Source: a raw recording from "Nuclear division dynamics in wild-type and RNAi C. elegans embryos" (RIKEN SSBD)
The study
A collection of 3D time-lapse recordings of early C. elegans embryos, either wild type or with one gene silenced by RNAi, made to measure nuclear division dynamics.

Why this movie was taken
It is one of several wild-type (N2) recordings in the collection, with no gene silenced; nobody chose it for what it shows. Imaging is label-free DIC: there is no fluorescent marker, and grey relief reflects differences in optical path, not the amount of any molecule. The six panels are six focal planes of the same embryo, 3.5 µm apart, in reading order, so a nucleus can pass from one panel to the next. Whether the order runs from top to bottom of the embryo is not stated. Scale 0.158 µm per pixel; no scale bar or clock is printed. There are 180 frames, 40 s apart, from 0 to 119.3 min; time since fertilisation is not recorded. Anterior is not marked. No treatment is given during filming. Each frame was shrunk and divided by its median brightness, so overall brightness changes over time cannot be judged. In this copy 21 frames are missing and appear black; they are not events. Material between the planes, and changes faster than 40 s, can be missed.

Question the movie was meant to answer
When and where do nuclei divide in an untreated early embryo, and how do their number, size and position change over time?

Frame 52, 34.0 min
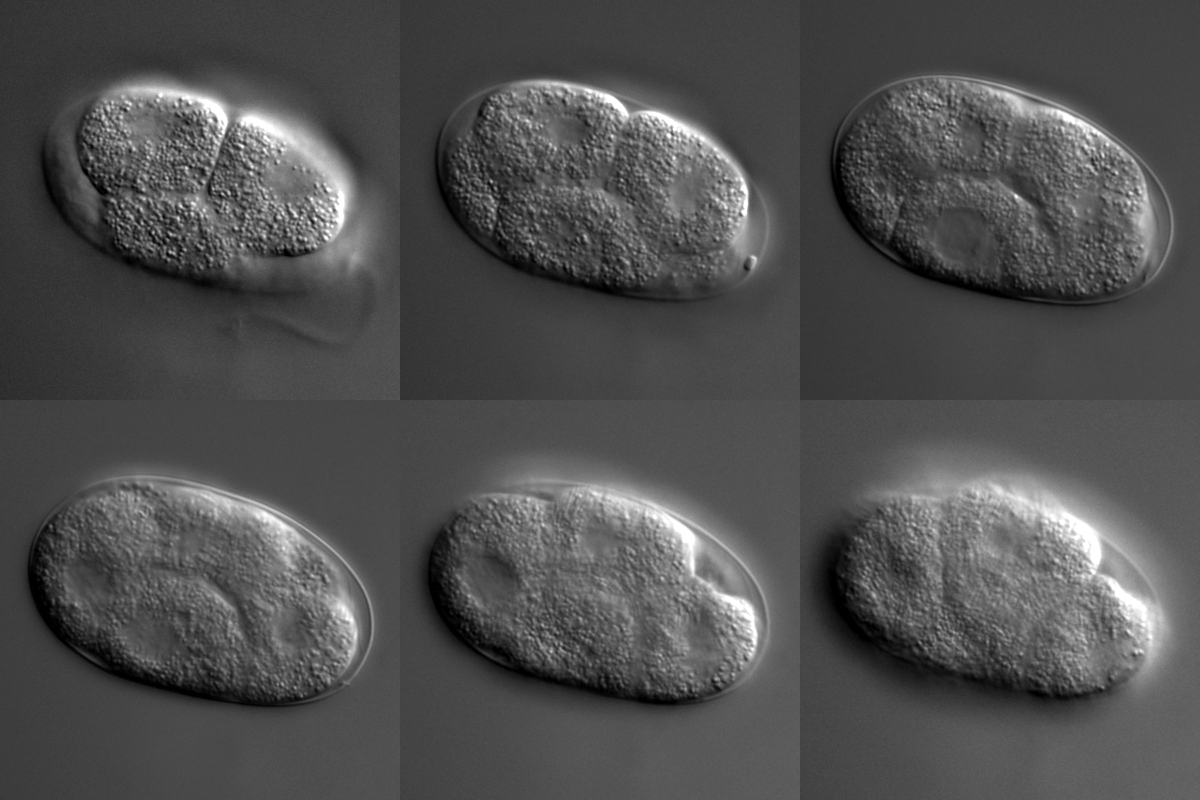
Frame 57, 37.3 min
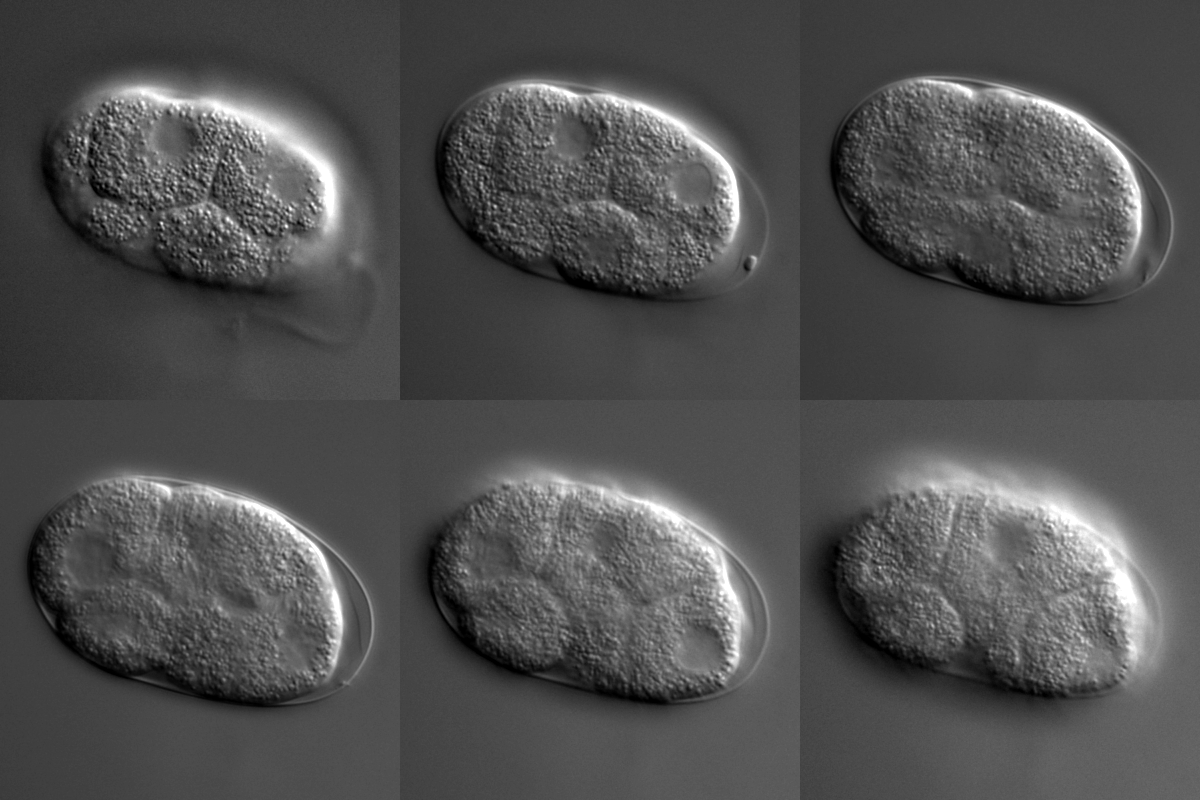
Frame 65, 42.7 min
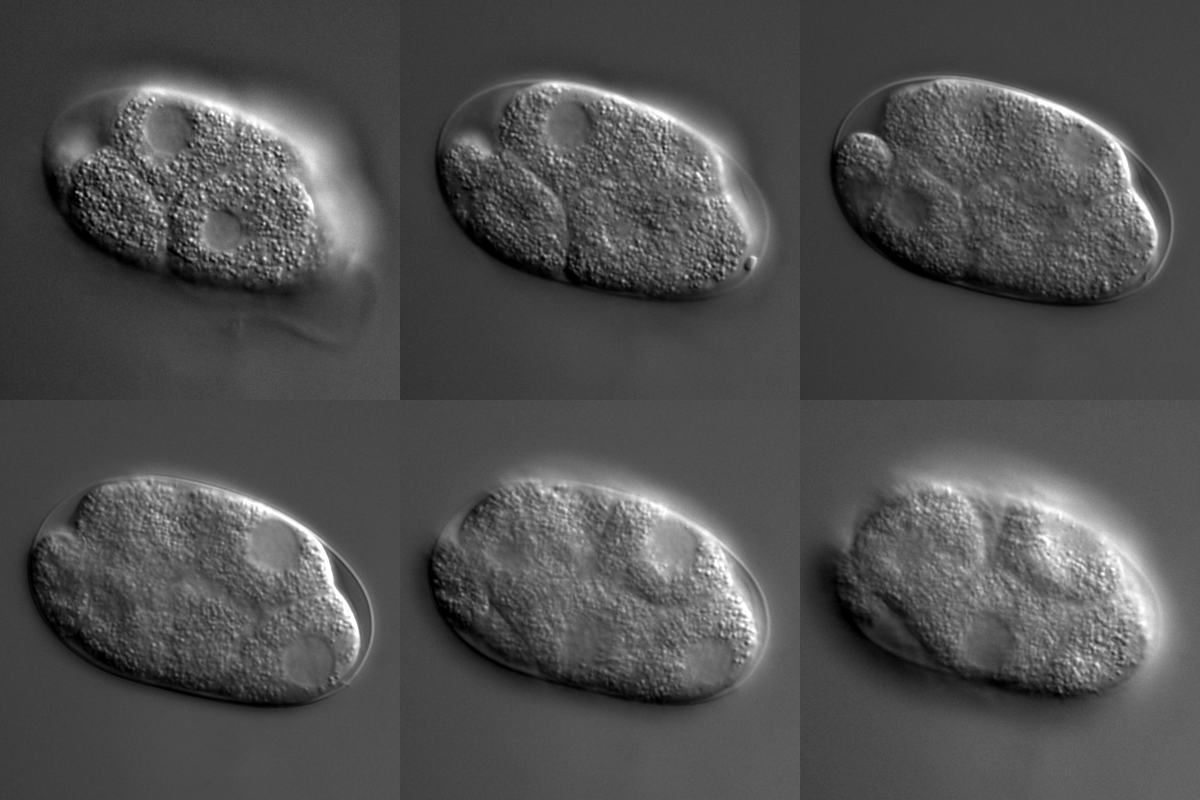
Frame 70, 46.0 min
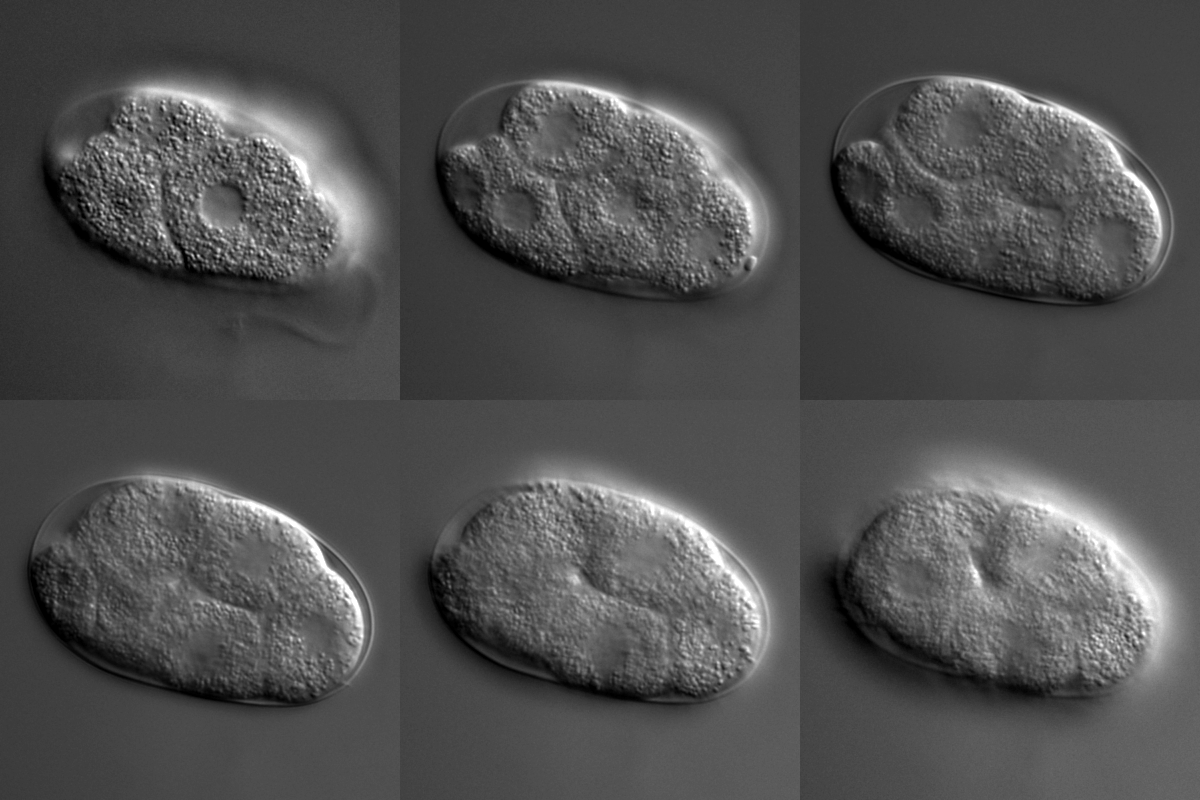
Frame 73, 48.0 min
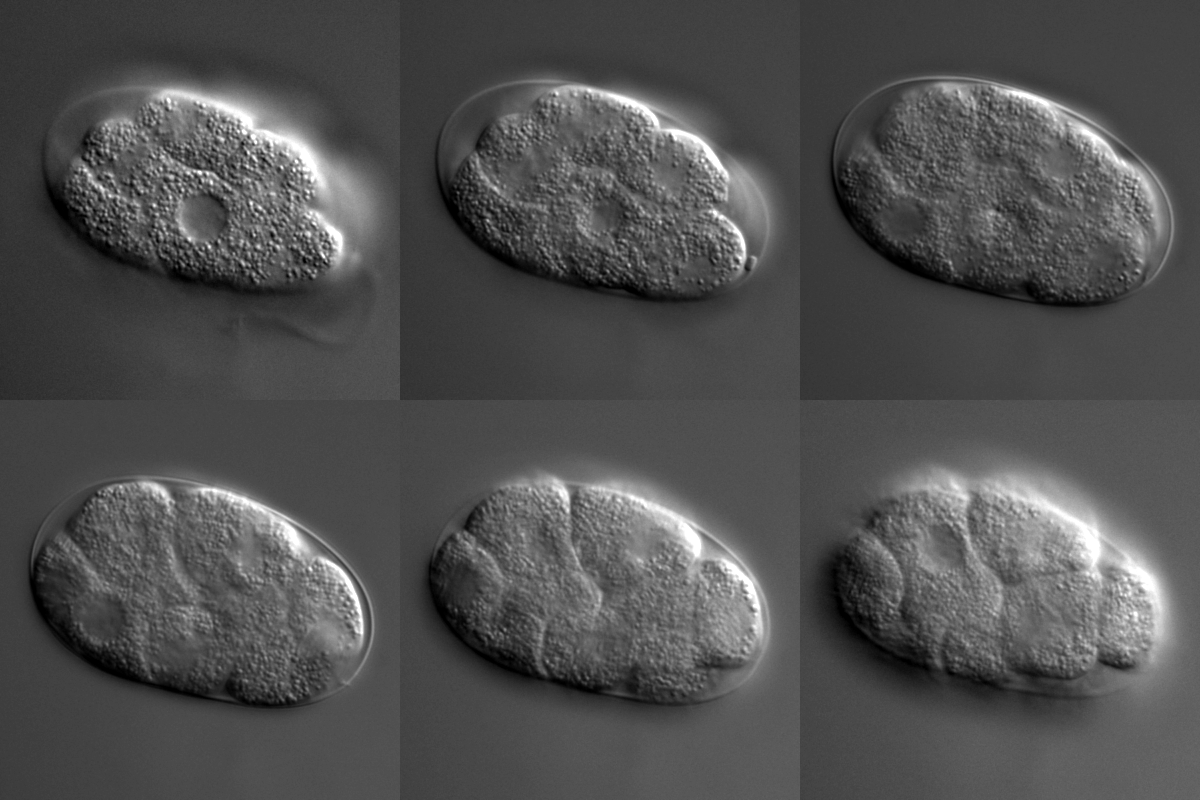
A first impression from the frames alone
The blastomeres roll together about the head-tail axis inside a stationary shell. Seen: between about 40.7 and 46 min MS's nucleus rises into the first plane and ABpr's moves dorsally and then sinks. The dorsal cleft beside C moves from the margin onto the deep face, while the shell and polar body stay put. The cleft moves with its cells, so it acts as a natural marker for the rotation on the opposite face. From other work, compressed embryos reorient and ABpl migrates chirally at this stage. Inference: collective rotation adds to individual migration. P2's unequal cleavage or stored left-right skew could supply the torque, but this movie cannot separate them.

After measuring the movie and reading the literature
Eight-cell worm embryo rolls inside its still shell
In one untreated worm embryo, six of six followed nuclei turned together by about 40 to 50 degrees around the head-tail axis while the shell stayed still; none of three other embryos showed such a unified turn.

At the eight-cell stage of C. elegans the left-right pattern is being laid down, and ABpl is known to cross the embryo. The first reader proposed that the cells also roll together inside the shell. That holds in this embryo, but as a near-rigid turn in only one of the four wild types examined.

Between 40.7 and 46.0 min the near ABp daughter moves dorsally and sinks, the dorsal ABa daughter sinks, the deep cells move ventrally and MS comes up to the near face. One rotation about the long axis, 38 degrees by 43.3 min and 51 by 46.0, accounts for 87-88% of the movement of six nuclei; six of six turn the same way. E and MS take part, so this is not only AB migration. The polar body and a debris thread stay within a pixel through 46 min, so the egg did not turn.

Several results limit this. Four frames around the fast step are black, so most of the turn rests on its end points, with nuclei linked by hand. Tissue flow, which needs no identities, has the same sense and size as the nuclear turn only in the gap-free frames 65-70 (16 against 13 degrees); across the gap it gives about 4 degrees from few matched blocks. Linked nuclei show no rotation in frames 57-62. Six planes at 3.5 um could blur or clip depth, but would not by themselves make opposite faces slide oppositely; brightness scaling cannot either.

The reader stopped before a reversal: flow runs back sharply at 46.7-48 min as AB granddaughters divide. Three of three non-dividing nuclei turn back, but not significantly.

In the other three wild types one rotation explains only 18-40% of movement, never significantly; in wt_N2_030131_02 ABpl makes the longest move while two neighbours hardly shift. Net shear has the same handedness in four of four embryos, yet the windows were chosen afterwards and the earlier ABa/ABp round is not consistent, so a chiral drive is a hint.

No cause is tested. P2 cleavage, stored skew and coverslip flattening all remain possible; uncompressed or perturbed embryos would be needed.

The record does not report it. The nearest paper opened, Caroti 2021, describes ABpl's long movement at this stage; rotational rearrangement with fixed direction is also in print. What is left is the joint turn of E, MS and AB cells against the shell in one embryo. Pohl and Bao 2010 and Jelier 2016 were not read and may contain it, so I call it a new case of a known kind.

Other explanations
1. Individual migration only (mainly ABpl): about 12% here, because 6 of 6 nuclei turn with 2.2-2.5 um residual; it is the better account of the other three embryos. 
2. Egg or stage rolling, or drift: about 2%; polar body and thread stay put. 
3. Wrong linking across black frames or depth clipping: about 6%; gap-free frames 65-70 show the same sense, but only 13-16 of the 51 degrees. 
Candidate drives, none tested here: P2 cleavage (coincides with the fast step in this movie; in wt_N2_030304_01 the later turn follows P3's appearance, and in wt_N2_030131_02 the turn comes around EMS/P2 division, by eye); release of left-right skew; reorientation of a flattened embryo. The needed tests (uncompressed embryos, altered chiral flow, timed P2 block) cannot be run on these files.

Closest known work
Nearest opened: PMC8484649 (Caroti 2021). Same: the seven- to eight-cell stage, ABpl moves a long way across the embryo, tied to left-right asymmetry. Different: reported as movement of ABpl; its Procrustes alignment would remove a whole-embryo roll. Left as new: E, MS and the AB cells turning together against the shell in one embryo. 
PMC6776615 (Pohl group 2019, opened): summarises "chiral morphogenesis, a rotational cell rearrangement with invariant directionality"; no roll against the shell in the passages read. 
PMC7394549 (Pimpale 2020, opened): AB division skews and, citing Schonegg 2014, whole rotation at the zygote division. PMC4269833 (Naganathan 2014, opened): skew at the ABa/ABp division. PMC12236823, PMC13242636, PMC5769634 (opened): nothing of this kind in the passages read. 
Not opened, seen only as references: Pohl and Bao 2010 (PMC2952354) and Jelier 2016 on mechanically deformed embryos; either may already describe it. From memory the latter reports corrective rotation: a lead, not a test.

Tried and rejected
Automatic linking: too sparse or failing in the other movies at this stage, with wrong links in this one; where it ran there, fits were not significant (for example wt_N2_030304_01 54-60, R2 0.29, p=0.38; wt_N2_030213_03 58-62, R2 0.39, p=0.51). Flow angle across black frames: unreliable. A first geometry routine failed on one movie and was replaced. Consistent handedness at the ABa/ABp division: rejected, three embryos one way and one the other. One shared rigid roll in all wild types: rejected.

